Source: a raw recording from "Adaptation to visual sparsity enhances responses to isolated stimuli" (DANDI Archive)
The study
The authors image genetically targeted neurons of the motion-vision pathways in the optic lobe of living, head-fixed female Drosophila (2-7 days old) viewing light and dark patterns. They ask how these neurons adapt to stimulus sparsity, that is, whether contrast changes are rare and isolated or dense. The optic lobe is built of repeating columns; neighbouring columns serve neighbouring points of the visual field.

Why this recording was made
It is one of many, covering several cell types, and was not chosen for what it shows. Here Mi1 neurons (ON-pathway, i.e. brightening, medulla cells) express GCaMP6f (UAS-GC6f, R19F01; brighter = more calcium). One two-photon plane. Top: fluorescence. Bottom: change from each pixel's clip median (grey none, white brighter, black dimmer). One minute from 2.4 min into a 15 min recording; 168 frames, each averaging 3 raw frames, about 0.36 s apart. Times are approximate because the frame rate (8.45 per s) was inferred. Smoothed, background subtracted, fixed contrast; scale not recorded; the picture may be rotated or mirrored. Stimulus identity and times are not in the file. Speckle is photon noise; paired black and white edges may be tissue motion; faint stripes may be stray stimulus light. No bleaching correction was made.

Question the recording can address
Does Mi1 calcium change during this minute, and if so where, when and in which direction?

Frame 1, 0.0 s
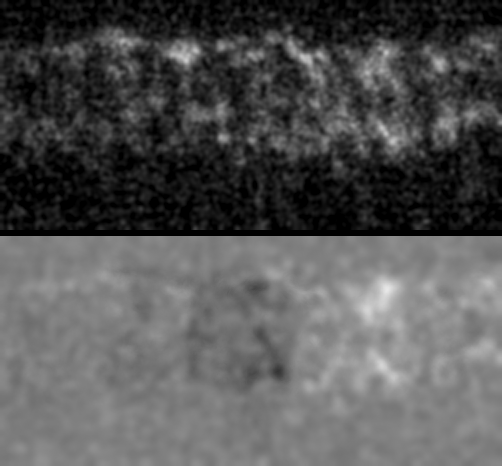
Mi1 neurons carry brightening signals down the columns of the medulla, roughly one cell per column, so neighbouring cells report neighbouring points in visual space. From other work, light hyperpolarises L1 cells and so reduces their glutamate release, which lets Mi1 depolarise; its cholinergic terminals then excite T4 motion detectors. The chloride channels GluClα (glutamate) and Rdl (GABA) share this sign inversion, probably across several synapses, because removing GluClα from Mi1 alone leaves its ON responses intact (PMC6845231). GCaMP6f reports the accompanying calcium, slower than the voltage. The two bands of stronger fluorescence, joined by faint slanting processes, are probably two arbor layers of the same Mi1 population. I call them outer and inner only to tell them apart, because the depth axis is not labelled. The experiment probes how such responses depend on whether contrast changes are sparse or dense.

Calcium is already uneven across columns. One column group is above its clip median in both layers, as expected if whole Mi1 cells are active, while the adjacent group is below its median, including a thin oblique process ending in an inner arbor. Most columns on the far side of that low group sit near their median. This patchwork fits local light on one part of the visual field and darkness, or lateral inhibition, on the next, but the stimulus is unknown. One frame cannot show whether either group is rising or falling.

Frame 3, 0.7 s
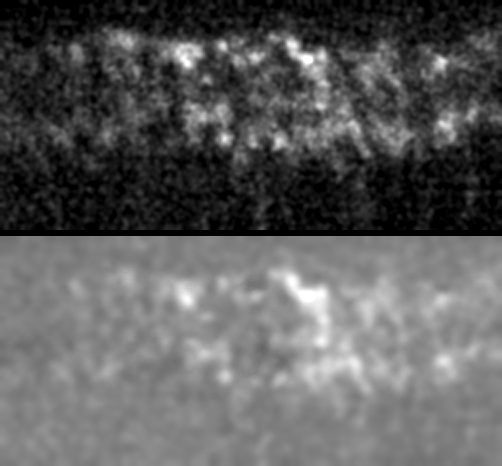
Mi1 activity shifts to different columns within a second, as expected of cells that respond briefly to local brightening. The group that was high at the start falls most of the way to its median by 0.4 s, while the neighbouring low group stays low. By 0.7 s, calcium rises steeply in columns between them, along outer arbor, connecting process and inner arbor, each about 80–90% above median, so the signal probably fills whole cells. Much of the low group also recovers to or above its median, and smaller rises appear in separate columns on both sides.

The rise is almost all in one direction across fixed arbors, which argues against tissue motion. L1 probably released its inhibition of Mi1 at several points in visual space. The scattered sites fit several bright patches better than one sweeping edge, though the stimulus is unknown. The low group was about 30% below median in outer and inner arbors alike through 0.4 s, so whole cells were probably lowered there too.

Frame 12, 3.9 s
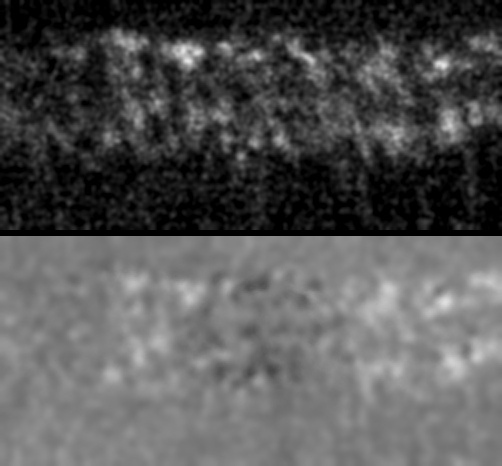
Mi1 columns take turns with calcium pulses lasting about a second, and then several rise together. The group that surged at 0.7 s keeps roughly half of its outer-arbor excess at 1.4 s, with less along its process, and a smaller excess until 3.5 s. A different group, beyond the low columns, begins to rise at 1.8 s, peaks steeply at 2.1 s in outer and inner arbors together, and is much reduced by 2.8 s. GCaMP6f decay probably sets part of the fall. At 3.2 s that group, the earlier one, the column at one end and both layers on the opposite flank all rise in the same frame, mostly by about 45–60%, as if several points in the visual field brightened at once.

Columns between the two main groups stay out of these surges: they dip below median in both layers at 1.4, 2.8 and 3.5 s, return close to median in between, and are about 20% low at 3.9 s. Mi1 therefore appears to hold resting calcium that can be lowered. Activating L1 lowers Mi1 calcium in other work (PMC6079023), so local darkening, with renewed L1 glutamate, is a likely cause; surround inhibition is another.

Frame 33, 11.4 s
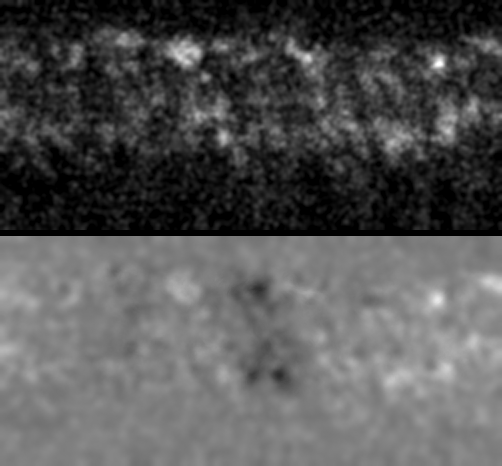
Mi1 calcium is now being lowered as clearly as it is raised, one column or small group at a time. Around 5.0 s the low region spreads across several columns. By 5.7 s most columns are above median, and by 6.4 s many outer arbors stay high, including the one that had been lowest, so that column swings from deficit to excess in under 1.5 s. This fits local darkening followed by brightening, or release from surround inhibition.

The central column then spends most of the interval low. From 6.7 to 9.2 s, and again at 11.0–11.4 s, a narrow deficit of up to about 40% follows its outer arbor, slanting process and inner arbors, as expected if one or two Mi1 cells are lowered along their length. Right beside it, columns rise in both layers at 8.2 s and again from 9.6 s, peak at 10.3 s about 60–70% above median, and are nearly back by 11.4 s, so opposite signals can sit side by side.

Columns on the far flank stay elevated from 3.9 to 11.4 s, probably by sustained drive or repeated pulses, so not every response is brief.

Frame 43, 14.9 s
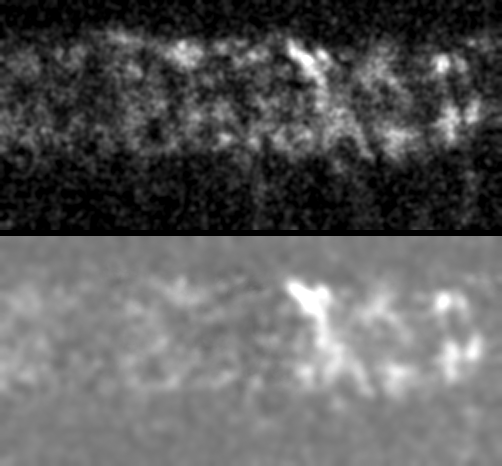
One Mi1 column, or a small group, now fires the strongest calcium pulse of this interval, and it does so in two steps. It sits near its median until 12.4 s, rises moderately by 13.1 s, holds or sags slightly to 14.2 s, then surges to about double its median by 14.9 s. Outer arbor, slanting process and inner branches rise together, so depolarisation probably spreads through whole cells. The second step may be fresh brightening added to sustained drive.

The neighbouring low column stays below median, with varying depth, to 13.1 s, comes close to median at 13.5–13.8 s, and is low again at 14.2–14.6 s, when its neighbour is already climbing. It returns to median at 14.9 s. Local darkness could lower it, and surround inhibition from its active neighbour could contribute; this sequence does not separate them.

Columns on the far flank stay elevated throughout, again suggesting sustained or repeated drive rather than one brief ON pulse.

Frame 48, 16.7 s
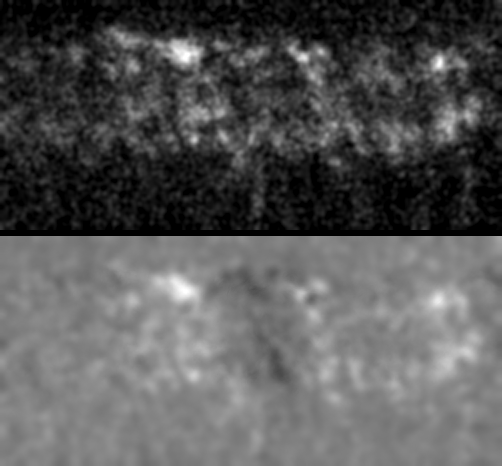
Mi1 activity passes to another column here, while the column between the old and new sites loses calcium. The column that surged at 14.9 s holds its peak to 15.3 s, then falls steeply, losing more than half of its excess by 16.0 s, with outer arbor and slanting process falling in step. A column group several columns away rises sharply at 15.3 s, by about 65% in its outer arbor and somewhat less in its inner arbor, and stays elevated through 16.7 s, so its drive probably lasts longer or repeats.

The column between them briefly joins this rise at 15.3 s, by 20–40%, then drops to about median by 15.6 s. A deficit appears in its inner arbor by 16.0 s and runs from outer to inner arbor by 16.7 s, about 25% below median. It grows as the surge fades, which suits local darkening across both columns. Delayed surround inhibition, including from the still-active group, remains possible.

The far flank weakens after 16.0 s but stays above median.

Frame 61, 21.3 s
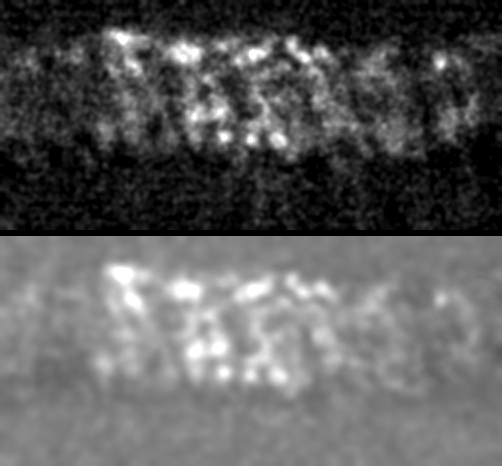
Mi1 activity goes from one column at a time to a joint surge, with several neighbouring columns gaining calcium within 0.7 s. The low column recovers by 17.4 s. The column beyond the 16.7 s site then surges in outer and inner arbors at 18.1 s, with weaker rises in the next two columns. Those fall to or slightly below median by 19.2 s, while the first stays partly elevated to 20.6 s, so its drive outlasts theirs.

The joint surge is staggered: the central column leads at 20.9 s, and by 21.3 s about four adjacent groups are strongly high in both layers, including one whose outer arbor was below median at 20.6 s. A bright patch covering several columns, perhaps with released inhibition, would explain this; a focus shift could contribute, because arbors are also sharp at 21.3 s, but the flanks brighten much less. The far flank had dropped close to median by 18.1 s, ending its long elevation, and it recovers only slightly now.

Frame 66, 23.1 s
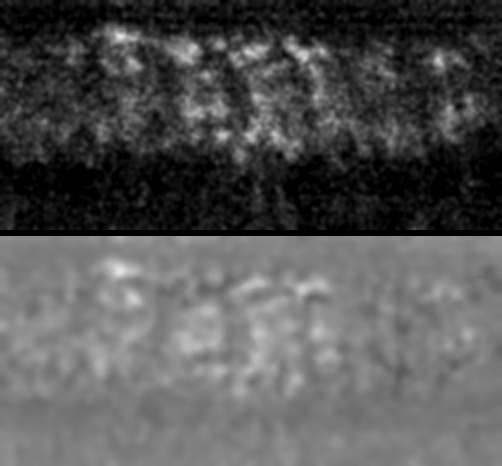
The joint Mi1 surge lasts about two seconds, sagging once on the way, before it ends across columns. At 21.7 s arbors lose contrast together and sharp inner spots blur, but most columns remain 30–60% above median, so a brief focus or position change probably accounts for the sag. Contrast returns by 22.0 s, the same groups stay high in both layers to 22.7 s, and much of the excess is gone by 23.1 s. Paired bright and dark edges along the outer arbors then reflect a tissue shift that is small compared with an arbor, so most of the loss is probably calcium, with GCaMP6f decay shaping it.

The end column is the most strongly raised, with its outer arbor high throughout and weakening only at 23.1 s, suggesting sustained or repeated drive.

Thin processes extend beyond the inner arbors, faintly visible at 23.1 s. If they are Mi1 cell-body fibres, the inner band lies nearer the medulla's outer face, since Mi1 somata lie outside it; other labelled neurites could also explain them.

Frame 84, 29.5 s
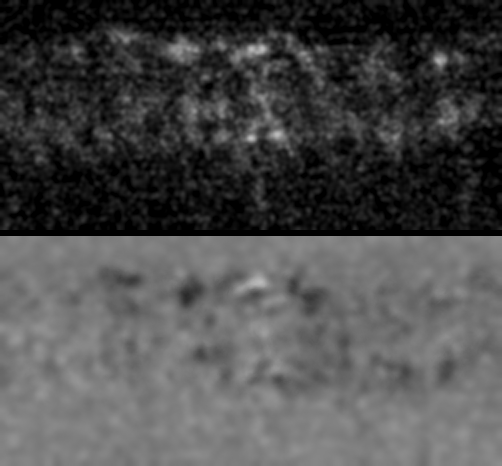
Mi1 columns return to separate activity after the joint surge, interrupted by one brief shared rise. By 24.1 s one central column remains high from outer to inner arbor, then approaches its median by 25.2 s. At 25.6 s the end column, the next group and the central column jump together, by roughly 40–90% in both layers, and most of this is gone one frame later. The column on the centre's other side and the far flank do not join, so a bright patch over part of the field fits better than a general change of signal. At 26.3 s groups on either side of the centre are modestly high; both weaken by 27.3 s as the central column rises again. It peaks at 27.7 and 28.4 s, joined by its neighbour's inner arbor, and has lost most of its excess by 29.5 s. Such repeats suit successive local brightenings.

The outer arbor on the centre's other side is at or below median from 24.1 s, whether the central column is active or quiet. Prolonged local darkness therefore fits better than inhibition from that neighbour alone. The end column crosses into deficit at 26.6 s, ending its long elevation. By 29.5 s several outer arbors are low, probably from reduced Mi1 drive, but the central arbor's paired edges suggest some motion.

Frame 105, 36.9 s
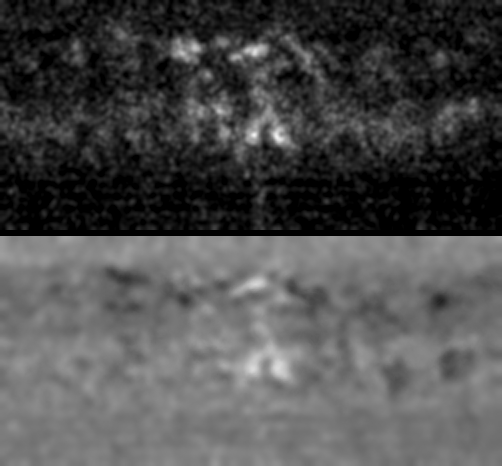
Calcium stays raised in the central Mi1 column in every frame from 29.8 s, while its neighbours respond more briefly or fall. The excess spans outer and inner arbors, with peaks of about 50–65% at 31.2 and 36.2 s. At 33.4 s the adjacent group on one side, whose outer arbor was low at 30.5 s, rises along outer arbor, process and inner spots. It is slightly below median by 34.4 s; its inner arbor rises again at 35.1 s, and it surges in both layers with the centre at 36.2 s. This fits repeated local brightening, with longer or more frequent drive to the central cell.

Most other columns, from the end column to the far flank, sink to about 20–50% below median by 36.9 s. Sustained darkness around a bright patch, or surround inhibition from it, could lower them.

The crescent along the central outer arbor and the thin deficits beside it recur with nearly the same shape, partly because the tissue has shifted slightly. The shift does not explain the main pattern: with arbors realigned, the central excess and its neighbours' deficits both remain.

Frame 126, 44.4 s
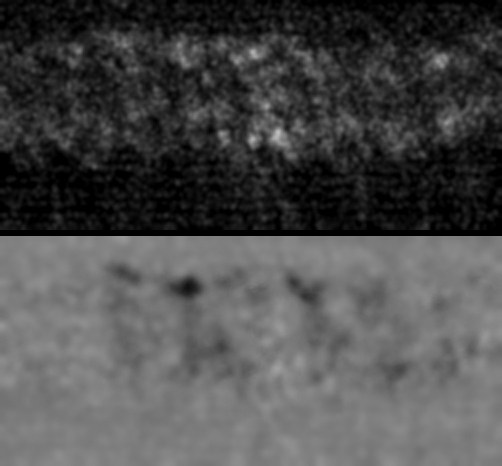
The central Mi1 column ends a long run of raised calcium that was made of repeated pulses rather than one plateau. It falls to median at 37.6 s, rises at 39.4 s in outer arbor, process and inner branches, and peaks at 40.8–41.2 s, about 55–70% above median. It then drops 15–20% below median at 42.6 s, rebounds by about 45% at 43.3 s, and is at or below median by 44.4 s. The adjacent group joins twice, at 39.0–39.4 s and more strongly at 40.8–41.5 s, in both layers; its inner spots are still slightly raised at 41.9 s, when its outer arbor has fallen. It then crosses into deficit, deepest in the outer arbor at 44.4 s and weaker along process and inner arbor. Renewed L1 glutamate during local darkening could explain these drops, although softer arbor contrast at 44.4 s suggests that focus contributes.

Columns outside this pair stay about 20–50% below median for most of the interval, so drive is confined to a narrow patch, perhaps with darkness or surround inhibition around it. The far flank, low in both layers through 44.0 s, partly recovers as the centre falls, so activity is not simply lost everywhere.

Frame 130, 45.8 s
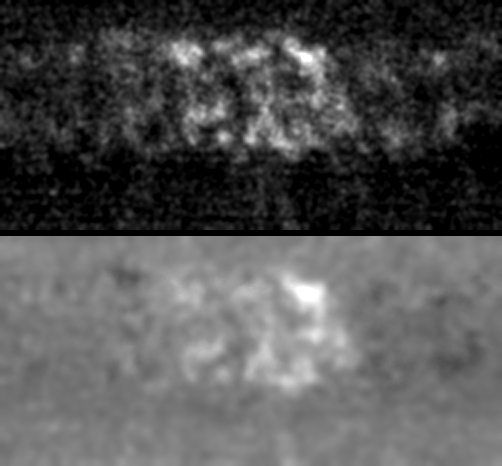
Several neighbouring Mi1 columns swing from lowered to raised calcium in about a second, led by one at the edge of the active group. Its outer arbor is still below median at 44.7 s, approaches median by 45.1 s as an inner spot brightens, and rises clearly by 45.4 s. By 45.8 s it surges strongly, with excess along the process and inner branches. The inner spot's lead need not mean calcium starts there, since the outer arbor was climbing out of a deficit. The formerly deepest column stays low to 45.1 s, then crosses to a modest excess. This staggered rise fits brightening, with L1 inhibition lifted, reaching neighbouring points at different times or strengths.

Arbors blurred through 45.1 s sharpen by 45.8 s, so focus recovery probably adds to the weaker rises, and more of the 44.4 s drop was probably defocus than I allowed. Yet one far flank dips slightly, so refocusing alone cannot explain the strongest surge; local darkness or surround inhibition may lower that flank.

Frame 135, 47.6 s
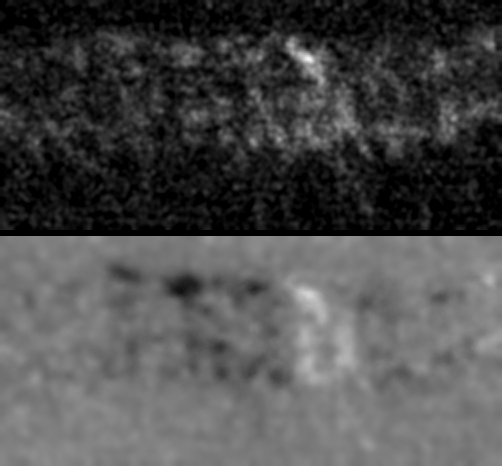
Mi1 activity narrows from a joint surge to one edge column, the same one that surged at 14.9 s, while the neighbours that had joined it cross into deficit. The edge column dips at 46.1 s, returns by 46.5 s and is strongly high again at 46.9 s, from outer arbor through the process to inner branches. It then fades in two steps but is still about a third above median at 47.6 s. The dip is shared by quiet columns as well as active ones and largely reverses within one frame, so it is probably a brief imaging change rather than calcium leaving and returning; arbors do not blur, so defocus is not supported.

The neighbours are already near or slightly below median at 46.9 s, when the edge column is strong. By 47.6 s their deficits form compact spots in both layers, about 50% below median in the two outer arbors. Darkness over those columns, with renewed L1 glutamate, or surround inhibition from the edge cell could lower them. Arbor contrast hardly changes and the edge column stays high, so real calcium loss is the better reading.

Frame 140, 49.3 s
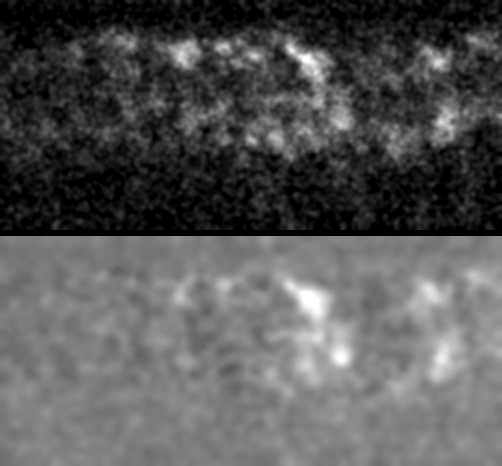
A second, separate Mi1 site switches on while the edge column weakens and then fires again. Across a quiet gap from the edge column lies the far flank, which had been raised during the first 17 s. It is below median at 47.9 s, rises in outer and inner arbors by 48.3 s, peaks around 49.0 s about 80% above median and is somewhat lower at 49.3 s. The edge column weakens, unevenly, to 48.6 s, then surges by 49.3 s from outer arbor to a compact inner spot. The outer arbors of the gap stay below or near median, so separate bright patches, each relieving L1 inhibition locally, fit better than one broad patch.

The low neighbours remain in deficit through 48.6 s, when the edge column is weak, and return to about median or above as it surges. This weakens the surround inhibition from the edge cell that I offered at 47.6 s; the lifting of local darkness fits better. Arbor contrast does not change as they recover, so refocusing is an unlikely cause.

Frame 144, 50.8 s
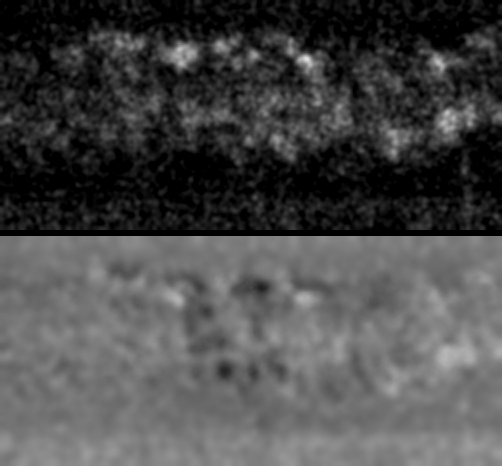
The edge Mi1 column sustains its surge for about a second, then loses most of its calcium as neighbouring columns cross from excess into deficit. Its outer arbor peaks at 49.7 s at about double its median, and outer arbor and inner branches stay strongly high through 50.1 s, when two neighbouring outer arbors also rise, so brightening probably reaches several columns.

By 50.4 s the edge excess is much weaker, and a deficit appears along a neighbouring process and inner spot while nearby outer arbors remain high. By 50.8 s that deficit spreads to several compact inner spots. Renewed L1 glutamate during local darkening fits this loss, though GCaMP6f decay sets part of the fall. Several outer arbors now have a dark edge outside and a bright edge inside, suggesting a small inward shift; this explains the unpaired inner spots less well.

The second site is again strongly raised at 49.7 s, although stray light probably lifts that whole region. Its inner arbor remains modestly raised at 50.8 s.

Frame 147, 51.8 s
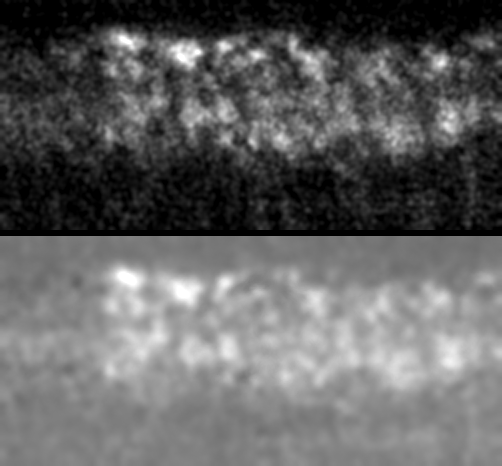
Mi1 cells switch together from lowered or near-median calcium to a broad excess within one sampling step, unlike the earlier column-by-column pulses. Through 51.1 s the compact inner-arbor deficits persist while most of the paired outer edges fade, so part of that loss was probably real calcium reduction rather than displacement. At 51.5 s several outer arbors and processes are still low. By 51.8 s nearly every column in the group is raised from outer to inner arbor, mostly by 50–90%. The two outer arbors at one end of the group gain most, the central outer arbor gains little, and the columns beyond the end gain only weakly.

Brightening over a wide stretch of visual space, relieving L1 inhibition in many columns at once, would explain this. The arbors do not sharpen as they brighten, so refocusing is a poor explanation; the signal also rises diffusely between them. Stray light explains it poorly too, since areas outside the arbors barely change and columns gain unequally. The second site's inner arbor, already modestly raised, climbs further.

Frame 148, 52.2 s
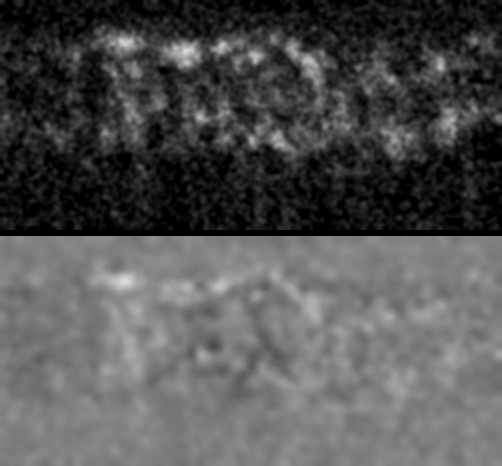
The broad Mi1 excess collapses within one sampling step, leaving clear elevation mainly in the end column, across the centre from the edge column that fired at 49.7 s. Its outer arbor stays about a third above median, with a weaker excess along its process, so local drive or slowly clearing calcium probably persists there. The outer arbor next to it is still bright in fluorescence but only slightly above its median, and the second site's inner arbor keeps only a small excess.

Ending ON drive and GCaMP6f decay could explain this fall, though it is abrupt: the diffuse signal between arbors disappears at the same moment while the arbors become more distinct. A brief change of imaging depth at 51.8 s therefore remains possible, as does a short, wide brightening.

Thin deficits now follow central processes, and a compact inner deficit lies beside a bright spot. The tissue has shifted slightly toward the inner band, so these are weaker evidence than the larger, unpaired losses for calcium lowered in individual Mi1 cells.

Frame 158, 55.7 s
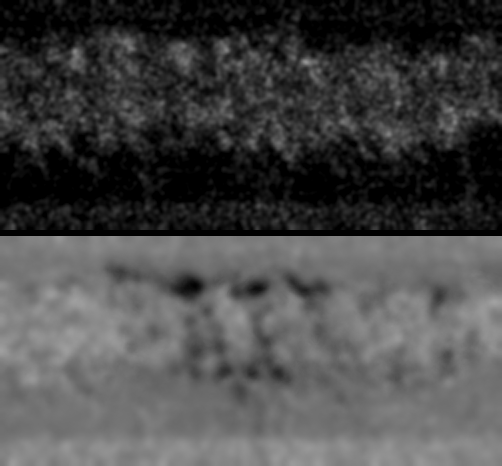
Central Mi1 columns swing between deficit and excess, and end clearly low. At 52.9 s the end column, the edge column and several others are raised, and the second site's inner arbor peaks. By 53.2 s mainly the end column's outer arbor stays high. Central processes and inner spots fall below median by 54.0 s. At 54.3 s a broad surge lifts the end and edge columns by about 50–70% and the gap columns by 30–55%. The centre rises less, to about 20% above median, and its low neighbour only partly recovers in its inner arbor. One frame later most of this is gone and the central deficit is back. Local darkening, with renewed L1 glutamate, fits a loss that returns to the same columns, and brief, wide brightening fits the surge between.

From 55.0 s the central deficits deepen, passing 50% in outer arbors at 55.7 s, and outer arbors darken across to the second site. Signal between the layers rises diffusely at 55.0–55.4 s and arbors lose contrast together, so defocus or stray light, as the band beyond the inner arbors at 55.7 s suggests, removes part of their peak signal. The central loss began before this blur, so real calcium reduction is best supported there.

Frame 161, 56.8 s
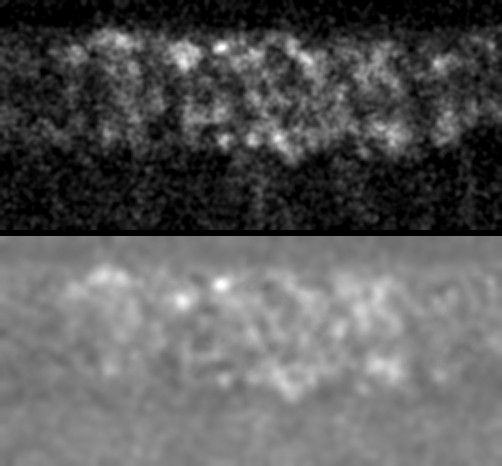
Mi1 columns stay low for most of this second, then swing to a broad excess within one sampling step. At 56.1 s outer arbors, slanting processes and inner spots of the central columns are about 45–65% below median, their deepest deficit. The arbors are sharp in that frame, so much of this loss is probably real calcium reduction rather than defocus, although columns elsewhere dim too. The deficit is weaker at 56.4 s and has lasted about 1.8 s since the surge at 54.3 s. By 56.8 s most are near or above median, with compact peaks in two neighbouring outer arbors and wider excess in the central inner arbors. Brightening over several columns, lifting L1 inhibition, could drive this.

Arbors blurred at 56.4 s sharpen at the same moment, so refocusing probably contributes to the swing. Columns in the gap beyond the edge column lead it: they are already slightly raised at 56.4 s and climb by 56.8 s, although stray light may lift them. Small deficits persist beside the brightest outer arbors and along one central process, so the recovery is uneven, or the tissue has shifted slightly.

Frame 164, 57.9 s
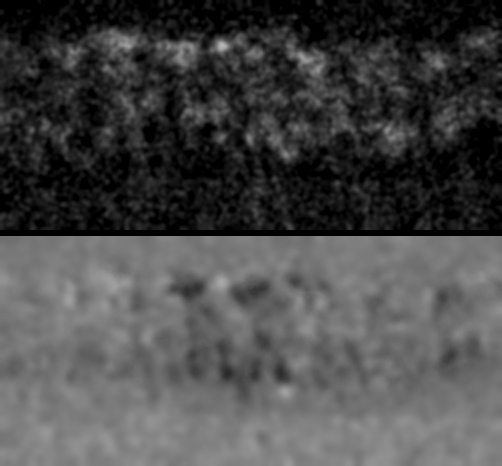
The Mi1 columns extend their joint excess briefly, then lose it within about 0.7 s, and the central columns end in clear deficit. At 57.2 s outer arbors strengthen and signal rises widely between the layers. The excess therefore outlasts the 56.8 s refocusing step, giving real ON drive slightly more weight, though focus may still contribute.

By 57.5 s central processes already dip below median while several outer arbors stay raised and distinct, so the fall is uneven. A diffuse band reaching beyond the inner arbors is probably stray light, making their remaining excess insecure. By 57.9 s deficits of about 30–50% mark central outer arbors and compact inner spots, and another appears in both layers of the far flank, beyond columns nearer their median. Local darkening, with L1 glutamate again inhibiting Mi1, could lower these columns, with GCaMP6f decay shaping the fall. Arbors are distinct at 57.9 s, so defocus does not explain the loss, although a bright spot beside one inner deficit suggests slight displacement.

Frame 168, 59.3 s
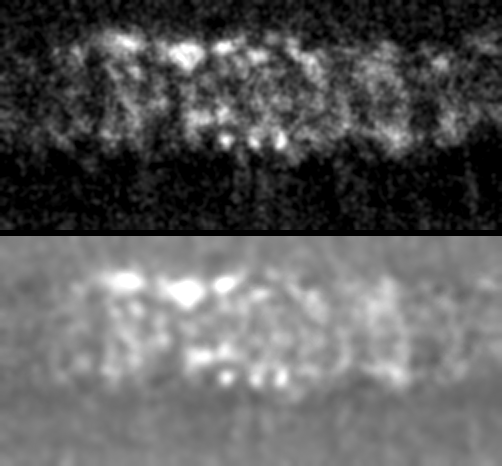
Central Mi1 columns stay low for most of this interval, then join a broad calcium surge within one sampling step. Their outer arbors, processes and inner branches remain below median through 58.6 s, as expected if local darkness keeps L1 glutamate inhibiting them. The process between two low columns stays near or slightly above median, so the loss is column-specific and not just defocus.

Recovery is staggered. By 58.9 s most deficits shrink, while two outer arbors flanking the still slightly low column rise first, one with a faint excess along its process. By 59.3 s that low column has the largest outer-arbor signal gain, and compact inner spots brighten where deficits lay at 57.9 s, so the surge reaches both layers. Brightening across several columns would explain this.

Arbors sharpen between 58.6 and 58.9 s, so refocusing may help the first recovery, but they sharpen little more as the surge itself appears, which favours real calcium. Stray light fits poorly, because tissue beyond the inner arbors darkens slightly, and the far flank gains little.

